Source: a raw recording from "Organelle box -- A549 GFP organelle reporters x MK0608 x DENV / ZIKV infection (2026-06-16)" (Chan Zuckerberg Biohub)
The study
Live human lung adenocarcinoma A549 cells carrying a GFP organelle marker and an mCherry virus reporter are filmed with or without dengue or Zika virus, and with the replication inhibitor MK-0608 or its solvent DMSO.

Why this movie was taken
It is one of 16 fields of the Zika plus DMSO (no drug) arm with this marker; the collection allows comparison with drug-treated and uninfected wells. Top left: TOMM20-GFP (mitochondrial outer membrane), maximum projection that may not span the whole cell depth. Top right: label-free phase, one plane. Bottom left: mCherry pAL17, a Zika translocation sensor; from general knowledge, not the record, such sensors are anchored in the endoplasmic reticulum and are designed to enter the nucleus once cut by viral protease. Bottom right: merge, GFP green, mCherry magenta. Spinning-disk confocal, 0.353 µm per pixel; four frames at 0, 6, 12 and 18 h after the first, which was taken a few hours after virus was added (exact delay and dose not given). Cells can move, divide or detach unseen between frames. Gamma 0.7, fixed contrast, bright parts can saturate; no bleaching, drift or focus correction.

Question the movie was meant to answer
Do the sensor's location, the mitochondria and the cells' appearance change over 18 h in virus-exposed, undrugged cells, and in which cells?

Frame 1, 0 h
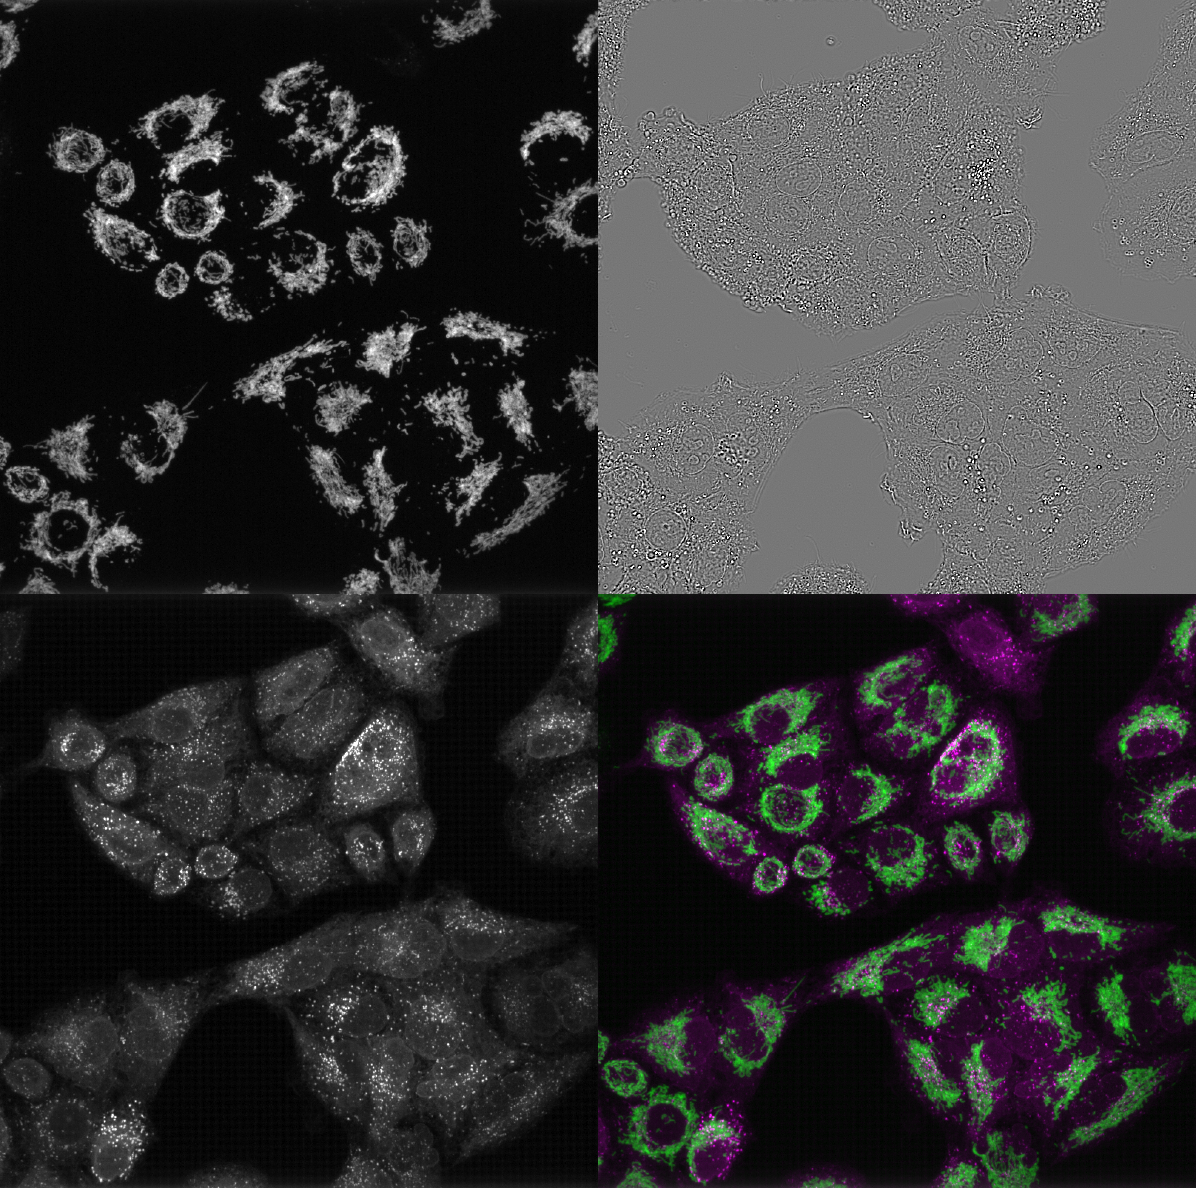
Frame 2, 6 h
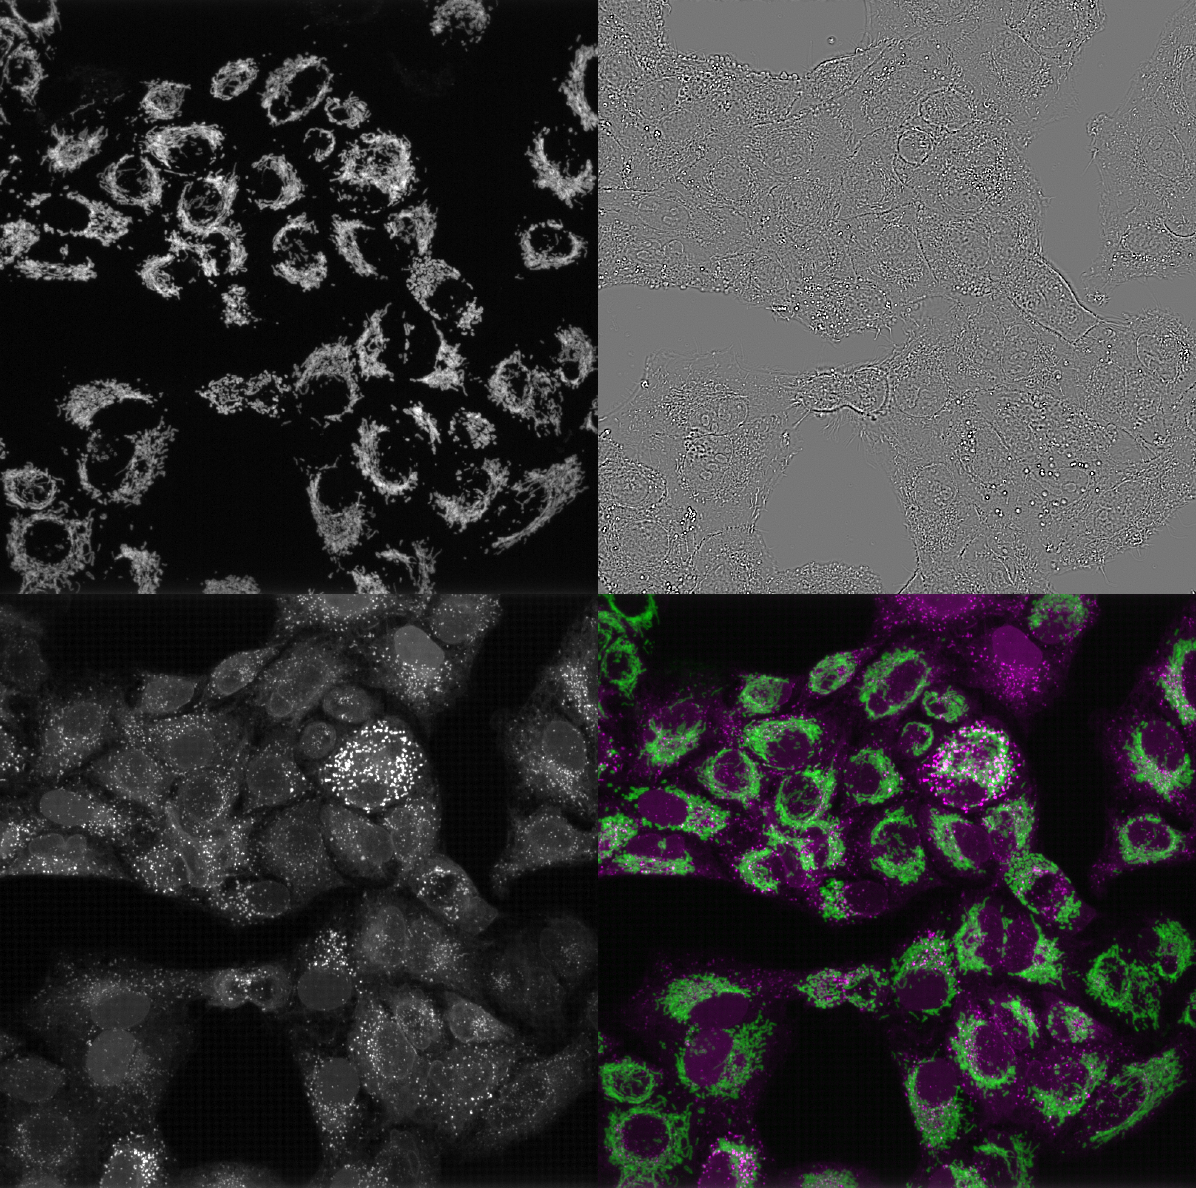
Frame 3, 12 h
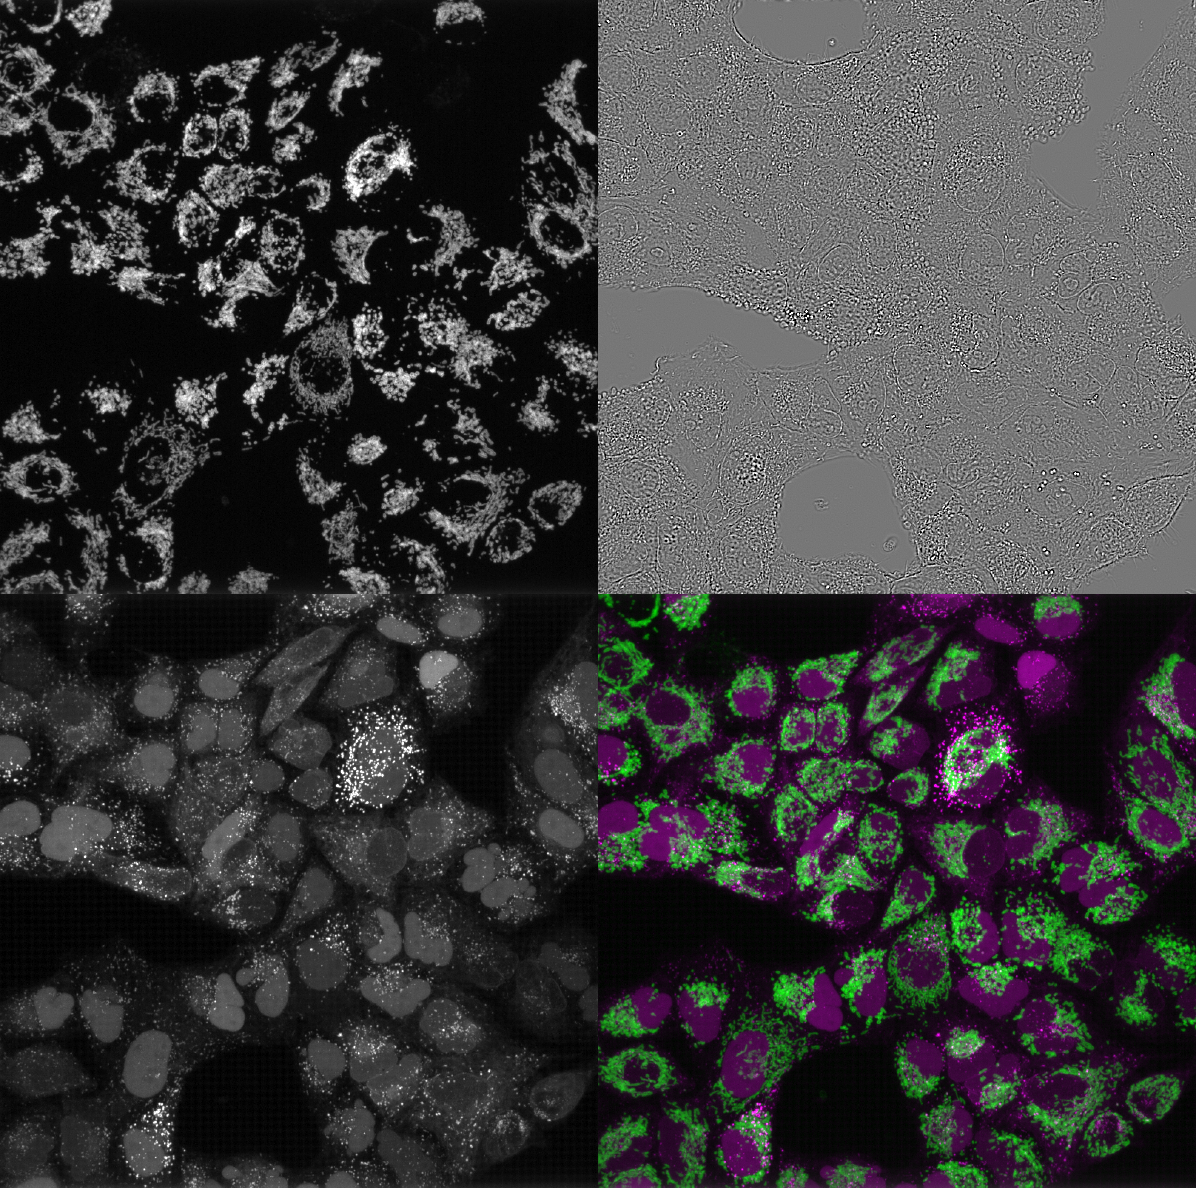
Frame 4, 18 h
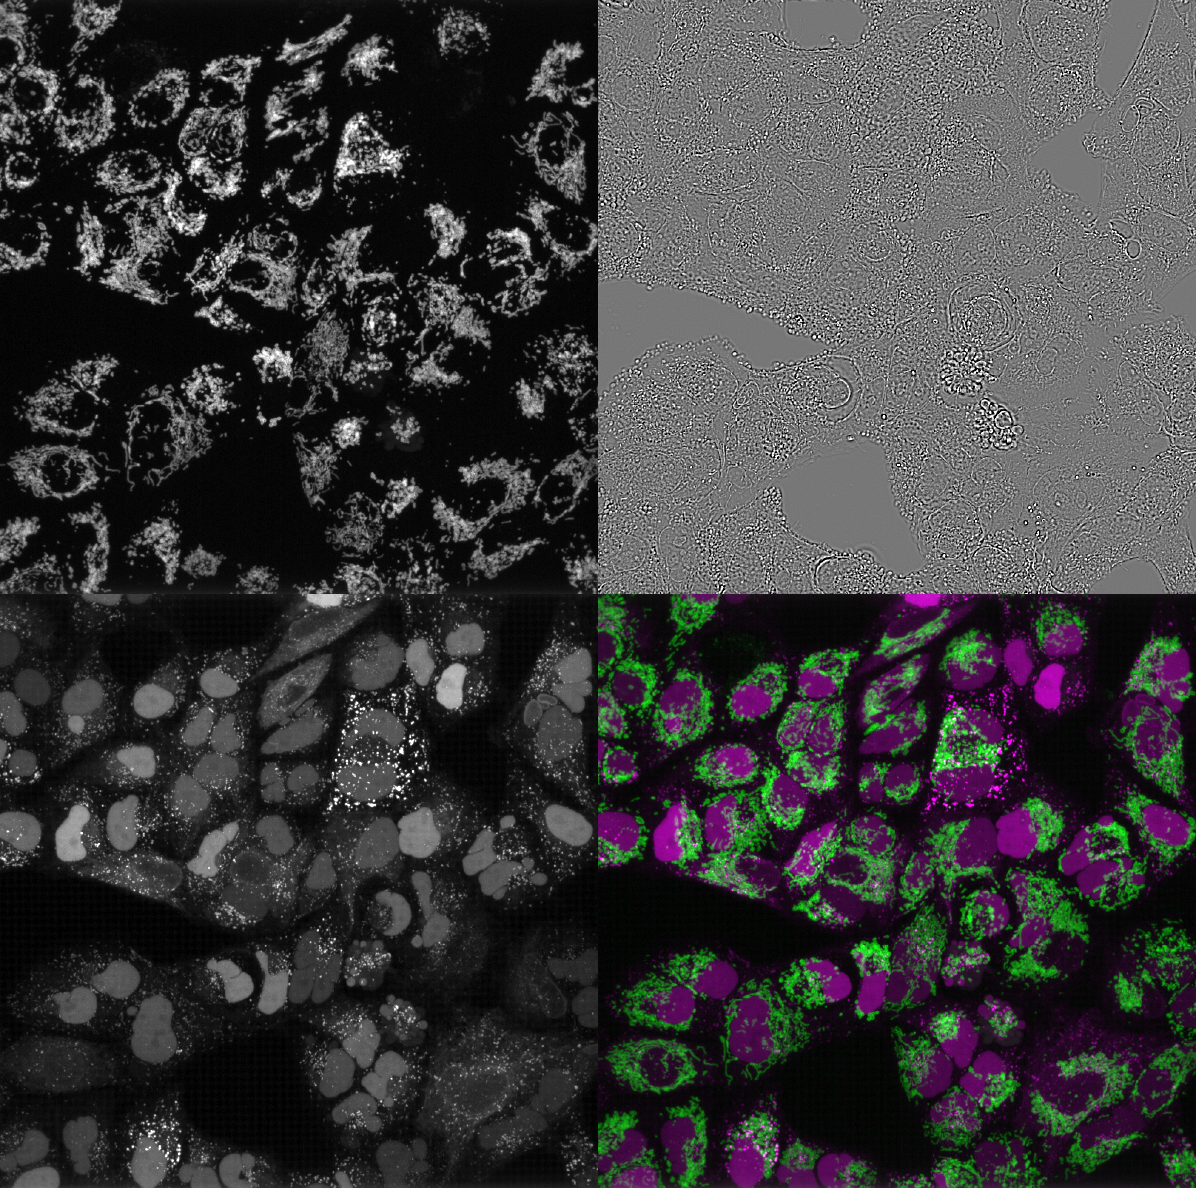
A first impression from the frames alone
Two whole cells in smooth round outlines beside neighbours with bent nuclei: possible cell-in-cell invasion. At 18 h two large smooth-edged round bodies in phase each hold a pAL17-filled nucleus and mitochondria, with a sensor-poor halo and a neighbouring nucleus bent aside. At the island junction a crescent nucleus curves around mitochondria, and a similar cell lay there at 12 h. Entosis typically gives an outer crescent nucleus around a vacuole. If real, engulfment of infected living cells would be an unusual fate and a possible route of virus transfer. A crescent wrapped around its own cell's mitochondria also fits simple nuclear indentation, and crowding alone could pack cells this way.

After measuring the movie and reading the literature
Round bodies beside bent nuclei: cell-in-cell not shown
One Zika-exposed lung cell ends the film inside an almost closed smooth outline and a second behind a curved arc, but no test here shows enclosure, and in the first the crescent-shaped nucleus is the rounded cell's own and was bent before the outline appeared.

No test available here can show whether one cell is inside another: there is no membrane label, no z-stack and nothing between frames six hours apart. Those are the tests the claim needs, and they were not run.

The reader reported two smooth round bodies at 18 h. One of the two, body A where the islands meet, has an almost closed outer ring about 25 µm across around a smaller rounded cell; the strongest ridge lies at a consistent radius in 17 of 24 directions, without a null baseline. Body B has only an arc around one end.

In entosis the outer nucleus is typically the crescent. In A the crescent lies inside the ring, belongs to the rounded cell and was already bent at 12 h, before a double outline was visible (solidity 0.76 both times). The neighbour's nucleus became more distorted, 0.91 to 0.64, which counts against my reading, but its facing edge is nearly straight rather than wrapped. At B the facing edge is mildly concave. Indented filled nuclei are visible in 3 of 3 Zika plus DMSO fields. Whether the virus causes this is untested; an unreliable solidity measure gave similar values with drug. One-sided clustering of Zika vesicles in A549 is known.

The clear rim is ambiguous. It is as dim as flat cytoplasm but more textured in phase. Mitochondria appear in it, yet the projected GFP channel could lay them over an empty vacuole, and the nearer part of the measured zone overlaps the inner body. A mitotic-looking uninfected cell has a similar but shallower rim. B's pair may have divided recently (inferred).

One of two other Zika plus DMSO fields has an ambiguous double outline; none of three drug-treated or uninfected fields does. This is too little, and not blind, to tie the form to infection. Phase is one plane, so projection did not create the outlines, though reconstruction ringing could add contours and projection could make stacked cells look nested.

I favour rounding or pressed cells with self-indented nuclei (about 65%). Enclosure, chiefly of A, stays possible (about 24%). The nearest paper opened, PMC5624876, already describes entosis in adherent epithelial cells; only the Zika setting would be new, and it is unproved. Virus transfer is untested. The archived 3D data could settle A.

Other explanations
1. True cell-in-cell, mainly A (1 body): about 24%. For: near-closed ring, compact inner body, clear zone, more distorted neighbour nucleus; inner nuclei can be irregular at later stages. Against: neighbour's facing edge does not wrap (2.8 of 12.2 px), no identified host. Untested: z-section, membrane.
2. Newly divided cells settling against neighbours: about 15% as a contributor to B, overlapping the main reading. For: figure-of-eight pair at 6 h. Against: division not filmed; identity across 6 h inferred.
3. Large clear bleb or vacuole in one cell: about 8%, most plausible for B's open crescent. Untested: no membrane marker.
4. Optical or projection effect alone: about 3%. Phase is a single plane, so projection did not make its outlines; they coincide with fluorescence boundaries. Reconstruction ringing could add parallel contours. Projection COULD make side-by-side or stacked cells look nested in the fluorescence, which is part of reading 1's uncertainty.
5. Crescent in A as the entotic HOST nucleus: disfavoured; it lies inside the ring and predates it.

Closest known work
Nearest: PMC5624876 (opened passages), entosis in adherent A431 and MCF7 at 1.5-2%; round inner cell in a large vacuole, crescent outer nucleus. Same: A's round body with clear zone. Differs: A's crescent is in the inner body; enclosure was proved there, not here; no virus. What would be new is only the Zika-infected A549 setting, and that is unproved.
PMC7563411 (opened passages): criteria are cell within cell, crescent OUTER nucleus, entotic vacuole; none is established here.
PMC5505699 (opened passages): adherent cells or daughters invade neighbours during or after mitosis. Same: possible recent division in B. Differs: proved enclosure, no virus.
PMC13288479 (opened passages): ZIKV replication vesicles cluster on one side of the nucleus in A549, with a microtubule cage. Same virus and cell line. Differs: passages read do not report crescent nuclei or engulfment.
PMC10754076 (opened passages): ZIKV compartments converge beside the nucleus; no nuclear shape in the passages read.
PMC9555206 (not opened, abstract): ZIKV-induced vacuoles in neural progenitors.

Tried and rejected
The first ring detector saturated (A 0.948, B 0.933, while many cells in all arms scored higher) and was dropped. The second scored A 2.47 and B 2.58, above that frame's 99.9th percentile of 2.12, but mitotic-looking, rounded and blebbing cells scored higher, so it cannot count enclosure. Automated solidity cannot compare arms because the segmentation does not isolate nuclei where the sensor stays out; for the record it gave frac<0.9 of 0.55, 0.31 and 0.57 in Zika+DMSO and 0.54 in Zika+drug at 18 h. Two rows of B's edge belonged to its own nucleus and were left out of the curvature fit. Angular ridge strength had no null baseline. A ring-wrapped nucleus candidate in C5_2 (x238 y265) had no clear surrounding outline.

